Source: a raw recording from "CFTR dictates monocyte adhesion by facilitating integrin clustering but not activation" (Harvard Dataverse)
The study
The authors ask how CFTR, the channel mutated in cystic fibrosis, affects monocyte adhesion and integrins. Flow-chamber recordings were made on three days, with or without the chemokine CCL2 and with 0, 10 or 50 uM CFTR inhibitor.

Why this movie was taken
It is one of many fields recorded to compare these conditions; 'Adherence' names the assay, not the behaviour of each cell. Here monocytes (source not recorded for this assay) have CCL2 and 10 uM inhibitor (compound and timing not recorded); no addition during the movie is recorded. The paper describes a chamber coated with P-selectin and ICAM-1. Greyscale is transmitted light with DIC-like relief; nothing is fluorescently labelled, so integrins cannot be seen. The dark band at the top appears to be the channel wall. Flow runs right to left (inferred); shear stress and time since perfusion began are unknown. Single panel, 512 x 512 px, about 0.97 um per pixel (inferred); 30 raw frames, 0.1 s apart (inferred), 0 to 2.9 s, without registration or shading correction. Cell density differs between fields.

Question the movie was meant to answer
How do monocytes exposed to CCL2 and 10 uM CFTR inhibitor behave on the coated surface under flow, and how many stay in place over this short recording?

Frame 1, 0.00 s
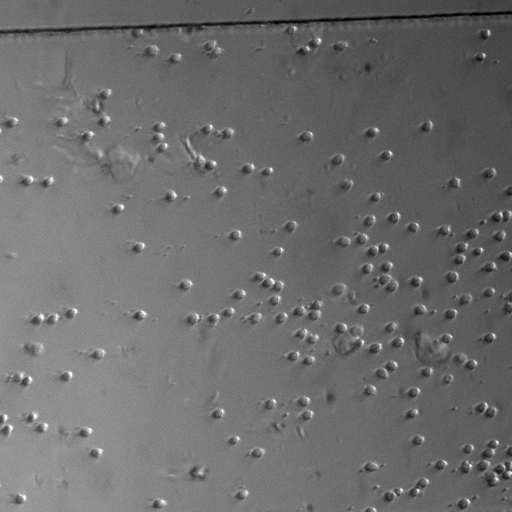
Monocytes are being held against flow by two kinds of bond that do different jobs. In other work, PSGL-1 on the microvilli of monocytes catches P-selectin with bonds that form and break quickly, so the cells roll. CCL2, acting through CCR2 and Gi signalling, then shifts β2 integrins such as LFA-1 toward high affinity, and their binding to ICAM-1 turns rolling into firm arrest. The experiment asks whether partly inhibiting CFTR changes that balance; how a chloride and bicarbonate channel would reach integrins is not something this assay can show.

Well over a hundred monocytes already lie at the surface, so capture came before the recording. They are more crowded toward the inferred upstream side, possibly because arriving cells bind there first or because the coating is uneven. Most are rounded, roughly 12 to 14 µm across, and not flattened, so few have begun to spread. Several carry a fine process pointing downstream in the close-up, perhaps a uropod or membrane drawn out by shear. Some sit in pairs or short rows, which could reflect capture by already bound neighbours or just chance. One frame cannot separate arrested cells from slow rollers; displacement over the next three seconds will.

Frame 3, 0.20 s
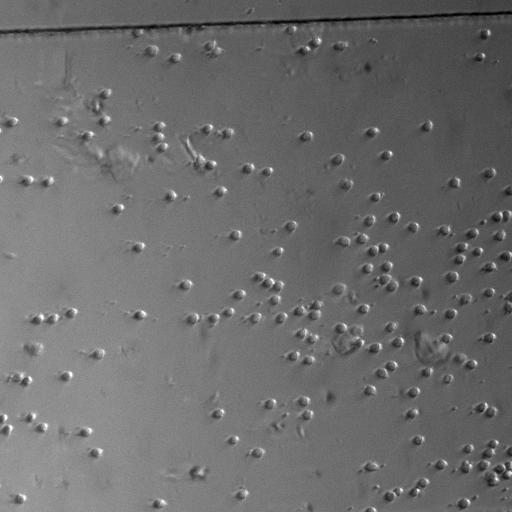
Nearly all the monocytes hold their places for these first 0.2 s, so their bonds are balancing whatever drag the flow applies. No cell visibly detaches and no new one is captured. At shear stresses common in such assays, an unbound cell near the surface would travel tens of micrometres in this time, but the shear here is unknown.

A few cells are exceptions: one near the channel wall at the upstream end, one at the upstream edge and two in the downstream half slip about 1 µm downstream, while fixed neighbours move less than 0.1 µm. That is roughly 5 µm/s, which would fit slow selectin-mediated rolling or a tether stretching under load before β2 integrins lock the cell. So short a path cannot tell these apart; only continued movement would.

The fine downstream processes keep their form. Stillness this brief fits integrin-mediated arrest, but also a pause between rolling steps.

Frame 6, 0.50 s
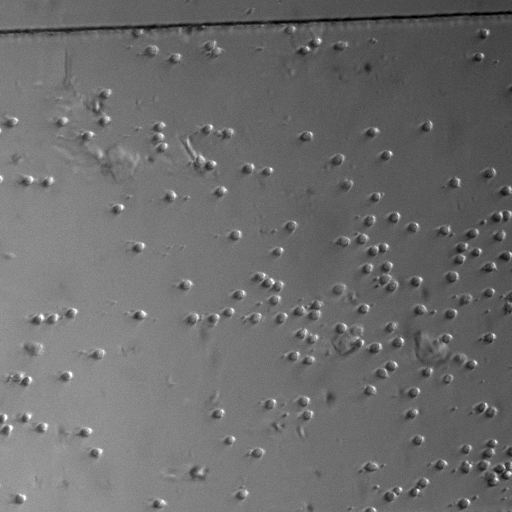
A small minority of monocytes now speeds up together along the surface while the great majority stay arrested. The two cells in the downstream half and the one at the upstream edge accelerate from about 5 to 12 to 17 µm/s, covering roughly 4 to 5 µm in 0.3 s. Several others, including two near the channel wall at the upstream end and a few in the upstream crowd, advance about 1 to 2 µm at the same moment.

Separate cells have no evident way to loosen their bonds in unison, so a brief rise in flow, loading all of them at once, is the likelier cause; uneven frame timing cannot be fully excluded. What differs is how each cell yields. The movers probably hang on few or fast P-selectin bonds, whereas their motionless neighbours resist the same drag, presumably through β2 integrins on ICAM-1. The movement fits rolling, though rotation is not resolved and drift with little adhesion remains possible if shear is low.

Another cell just begins to enter upstream at the margin, but its attachment is unclear. No arrested cell visibly detaches.

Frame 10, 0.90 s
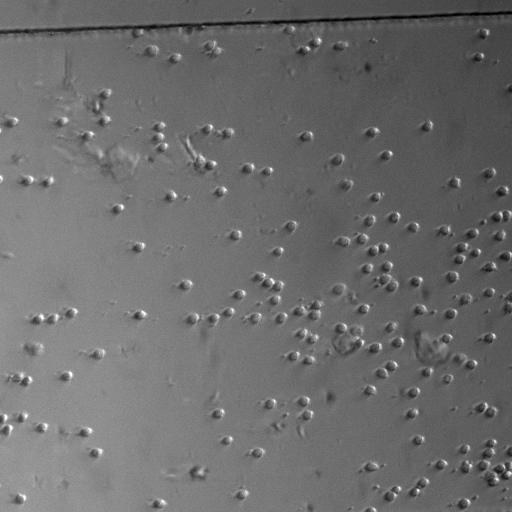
The creeping monocytes slow down together after their shared surge, while the arrested majority holds. The two cells in the downstream half and the one at the upstream edge each advance about 2.5 to 3.5 µm in 0.4 s, starting near 10 µm/s and falling to about 5 µm/s. Because widely separated cells decelerate in step, the drag on all of them has probably dropped; each gaining bonds at the same moment is less likely.

Two cells near the channel wall at the upstream end behave differently. They slipped about 1 to 2 µm during the surge and now stay still, while other movers continue. A tether pulled taut, new selectin bonds or β2 integrin engagement could have caught them; the movie cannot say which.

A few cells in the upstream crowd also creep by 1 to 2 µm. One of them swings around the side of a larger fixed neighbour without separating from it, so it may be held partly by its contact with that cell. Continued slow travel favours repeated P-selectin bond turnover over a single stretching tether, though weak drift remains an alternative.

No arrested cell lets go, and the downstream processes remain extended.

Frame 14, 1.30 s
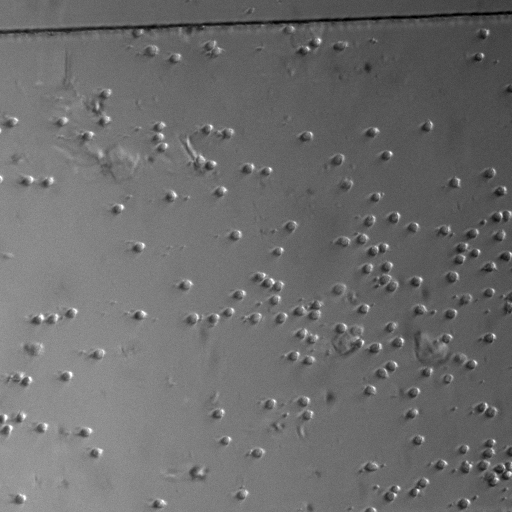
The rolling minority reaches its slowest pace so far, and a previously held monocyte begins to creep. The two downstream creepers advance about 1.5 to 2 µm in 0.4 s, roughly 4 µm/s, and the upstream-edge cell about 2 µm. Cells in the upstream crowd shift only about 0.5 to 1 µm. The slowing is shared by widely separated cells, which points to weaker flow and less force on every bond, though each cell could also be gaining P-selectin contacts or first β2 integrin links to ICAM-1.

The newly moving cell, near mid-field, was fixed until about 1.0 s and then advances almost 1 µm, just as the others are slow. A surge in drag therefore does not explain its release. It has more likely lost one or more of the bonds holding it, so its arrest was reversible rather than firmly locked by integrin.

The two cells near the channel wall that slipped earlier still hold. No arrested cell leaves the surface, and the downstream processes keep their form, giving no clear sign of relaxed drag.

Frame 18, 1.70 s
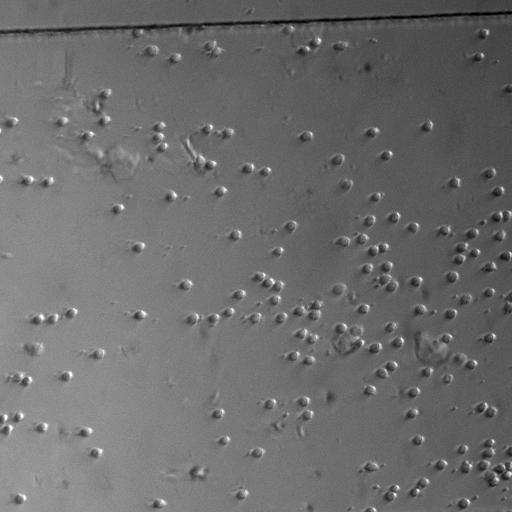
The rolling minority keeps travelling with the inferred flow and, from about 1.5 s, picks up speed again, so its bonds are still turning over rather than giving way to firm arrest. The upstream-edge cell and the furthest downstream creeper each move about 2 µm in 0.4 s, roughly 5 µm/s, and the other downstream creeper a little over 1 µm. Their rise is again shared with cells in the upstream crowd, so the earlier slowing was probably a dip in flow and not progress toward arrest. Selectin rolling is uneven in other work because a few bonds at the rear set each step, but independent bond breaks would not be expected to keep separate cells in step.

The mid-field monocyte released earlier now creeps about 1 µm, as do the one entering upstream and a few in the upstream crowd. These slower cells may bear more bonds, perhaps including some β2 integrin links to ICAM-1. The two wall-side cells that slipped in the first half second still hold.

Nearly all other monocytes stay fixed, none visibly detaches, and they remain rounded; spreading normally takes far longer than this recording.

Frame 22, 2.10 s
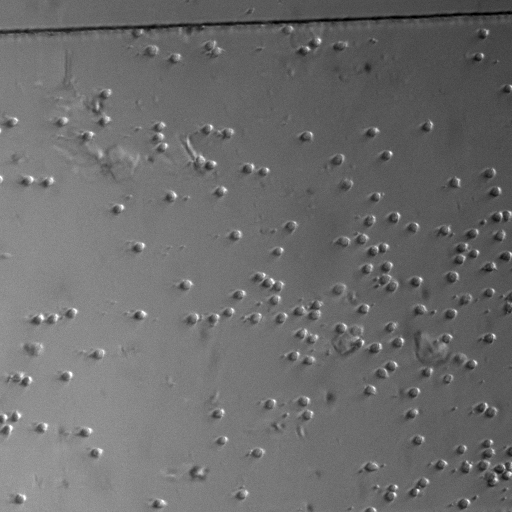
The rolling minority keeps gliding while the arrested majority holds, and a few cells sit between the two states. The upstream-edge cell and the two downstream creepers each advance about 2 to 3 µm in 0.4 s, roughly 5 to 7 µm/s. The upstream-edge cell moves in small steps with no resolvable pause, so its travel probably averages over several P-selectin bonds breaking and reforming rather than one tether giving way. Passive drift in weak flow could also look this smooth.

The mid-field monocyte, once held, now creeps at about 4 µm/s, and a previously fixed cell within an upstream cluster begins to edge forward by about half a micrometre or slightly more. Both suggest that some arrested cells are held by bonds that can let go and leave the cell rolling. The small cell swinging around its fixed neighbour advances over 1 µm more and is now almost level with it.

The creeper furthest downstream has come within about one cell diameter of two arrested monocytes. They may obstruct it, so a halt there would not by itself prove integrin-mediated arrest.

The entering cell and a few in the upstream crowd move about 1 to 2 µm, whereas the two wall-side cells at the upstream end show no clear shift. None detaches.

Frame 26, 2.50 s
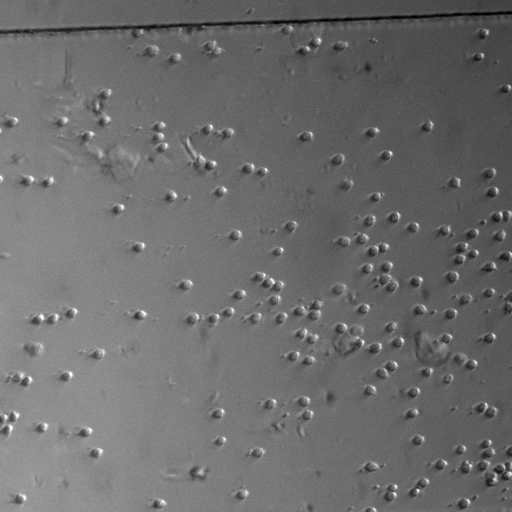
Monocytes now pass between creeping and holding in both directions, although most keep their state. In the upstream crowd, the small cell that had been swinging around a larger fixed neighbour stops at its flank from about 2.2 s. The contact probably helps hold it, through cell-cell bonds or shelter from the flow, so this halt does not by itself show integrin engagement. Meanwhile the formerly fixed cell in a nearby cluster slips about 1 µm further, as if its bonds are giving way under a load that its neighbours resist.

The upstream-edge cell advances about 2.5 µm in 0.4 s, roughly 6 µm/s, and the two downstream creepers about 2 µm each, roughly 4 to 5 µm/s, consistent with P-selectin bonds that keep being replaced without enough β2 integrin engagement to stop the cells.

The creeper furthest downstream now appears to abut an arrested monocyte yet has not stopped, so the neighbour has not blocked it so far. The mid-field monocyte creeps just over 1 µm and closes on a fixed neighbour. Such approaches could turn a chance encounter into a pair, one possible origin of the pairs seen at the start, although in other work leukocytes also bind each other through PSGL-1 and L-selectin.

The entering cell moves about 2 µm. No arrested cell detaches.

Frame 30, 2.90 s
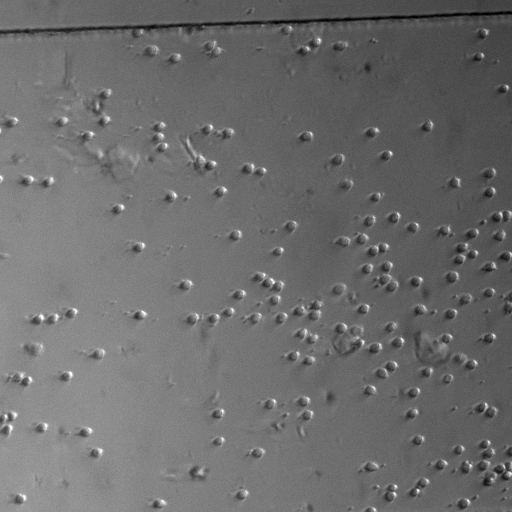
The recording ends with monocytes still in two states: most arrested, and about ten creeping downstream, presumably on P-selectin bonds that keep turning over. The upstream-edge cell advances nearly 3 µm in steady steps (about 7 µm/s), the two downstream creepers and the mid-field cell about 1.5 to 2 µm each. The downstream creeper touching an arrested monocyte still edges forward.

The once-fixed cell in the upstream cluster gathers speed and moves nearly 3 µm, while the monocyte beside it stays fixed. Since both should feel similar flow, they probably differ in β2 integrin engagement or local ligand, and the mover appears to be losing its hold. The small cell that came to rest against its larger neighbour remains still, as do the two wall-side cells that slipped early.

Over 2.9 s the main movers have travelled about one cell diameter or more, which favours rolling over one stretching tether, though weakly bound drift remains possible. Arrest is therefore mostly stable but not fixed: a few cells have stopped and two held ones have begun to creep. No arrested cell visibly leaves the surface. Roughly nine in ten thus held, but without the untreated and 50 µM fields this says nothing about CFTR's contribution.

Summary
Monocytes resist flow with fast-turnover P-selectin bonds that allow rolling and, after CCL2 signalling, with activated β2 integrins that bind ICAM-1 and stop them. This division of labour is known from other work [PMC3392659]. At 0.00 s about 150 rounded monocytes were already bound, so capture came earlier.

Most held position to 2.90 s and none visibly detached. About a dozen crept downstream. The upstream-edge cell and two downstream creepers travelled about 15 to 20 µm. All three surged together to 12 to 17 µm/s between 0.20 and 0.50 s, then continued at roughly 4 to 7 µm/s. Slower cells in the upstream crowd averaged about 1 to 3 µm/s. Travel of a cell diameter beside fixed neighbours fits rolling, but rotation was not resolved.

A few cells changed state. Two near the channel wall slipped 1 to 2 µm by 0.50 s, then held. The mid-field cell held until about 1.0 s, then crept 6 to 7 µm. A cell in an upstream cluster held until about 1.8 s, then slipped about 4 µm. A small cell swung around a fixed neighbour and stopped beside it from about 2.2 s.

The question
Partly answered. With CCL2 and 10 µM inhibitor, roughly nine in ten monocytes stayed in place, and essentially all remained attached over 2.9 s. Comparing 0.00 and 2.90 s shows this retention; 0.50, 1.30 and 2.10 s separate continuous creepers from cells that paused or started. The fraction is an estimate, because the upstream crowd and margins make exact counting hard.

Two further fields of this condition look alike: by one automated measure about 6% of cells moved in each, as here. In single same-day fields without CCL2, about half moved with 10 µM inhibitor and about a third without it. CCL2 is thus associated with arrest even with 10 µM inhibitor present, but perfusion may have differed between runs.

The movie does not show that integrins cause the arrest, since shear and perfusion history are unknown and no integrin is blocked. It also cannot show CFTR's contribution: that needs the 0 and 50 µM fields with CCL2, and replicate days.

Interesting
First, two kinds of speed change overlap. Creepers across the field sped up and slowed in step, with a surge near 0.4 s and a smaller rise near 1.7 to 2.1 s, which points to a shared flow fluctuation, unless frame timing is uneven. Cells moving in step appear in the two sister fields, whereas rollers in the fields without CCL2 step independently. In other work, single tether breaks make rolling neutrophils jump individually [PMC4928115], so the creepers here may follow drag more passively. On top of this, the mid-field and cluster cells let go at their own times, so bond number or integrin affinity may fluctuate. Confidence is good for the synchrony and moderate for its cause; recording the shear, with longer tracking and a β2-blocking antibody, would test it.

Second, several creeping monocytes look smaller than their arrested neighbours. They could be a subset with fewer adhesion molecules, another leukocyte type, or cells with less contact area. Confidence is low, because the difference is only about 1 to 2 µm and the upstream-edge mover is not obviously small. Measuring size against speed and staining for CD14, CD16 and lymphocyte markers would help.

Third, contact with a bound neighbour may have different effects. The small upstream-crowd cell kept contact while it swung round its neighbour and then stopped, while the furthest downstream creeper kept edging forward in contact. Cell-cell bonds or simple obstruction could explain the halt. Confidence is low; blocking L-selectin or PSGL-1 on bound cells, with inert beads as obstacles, could separate these.

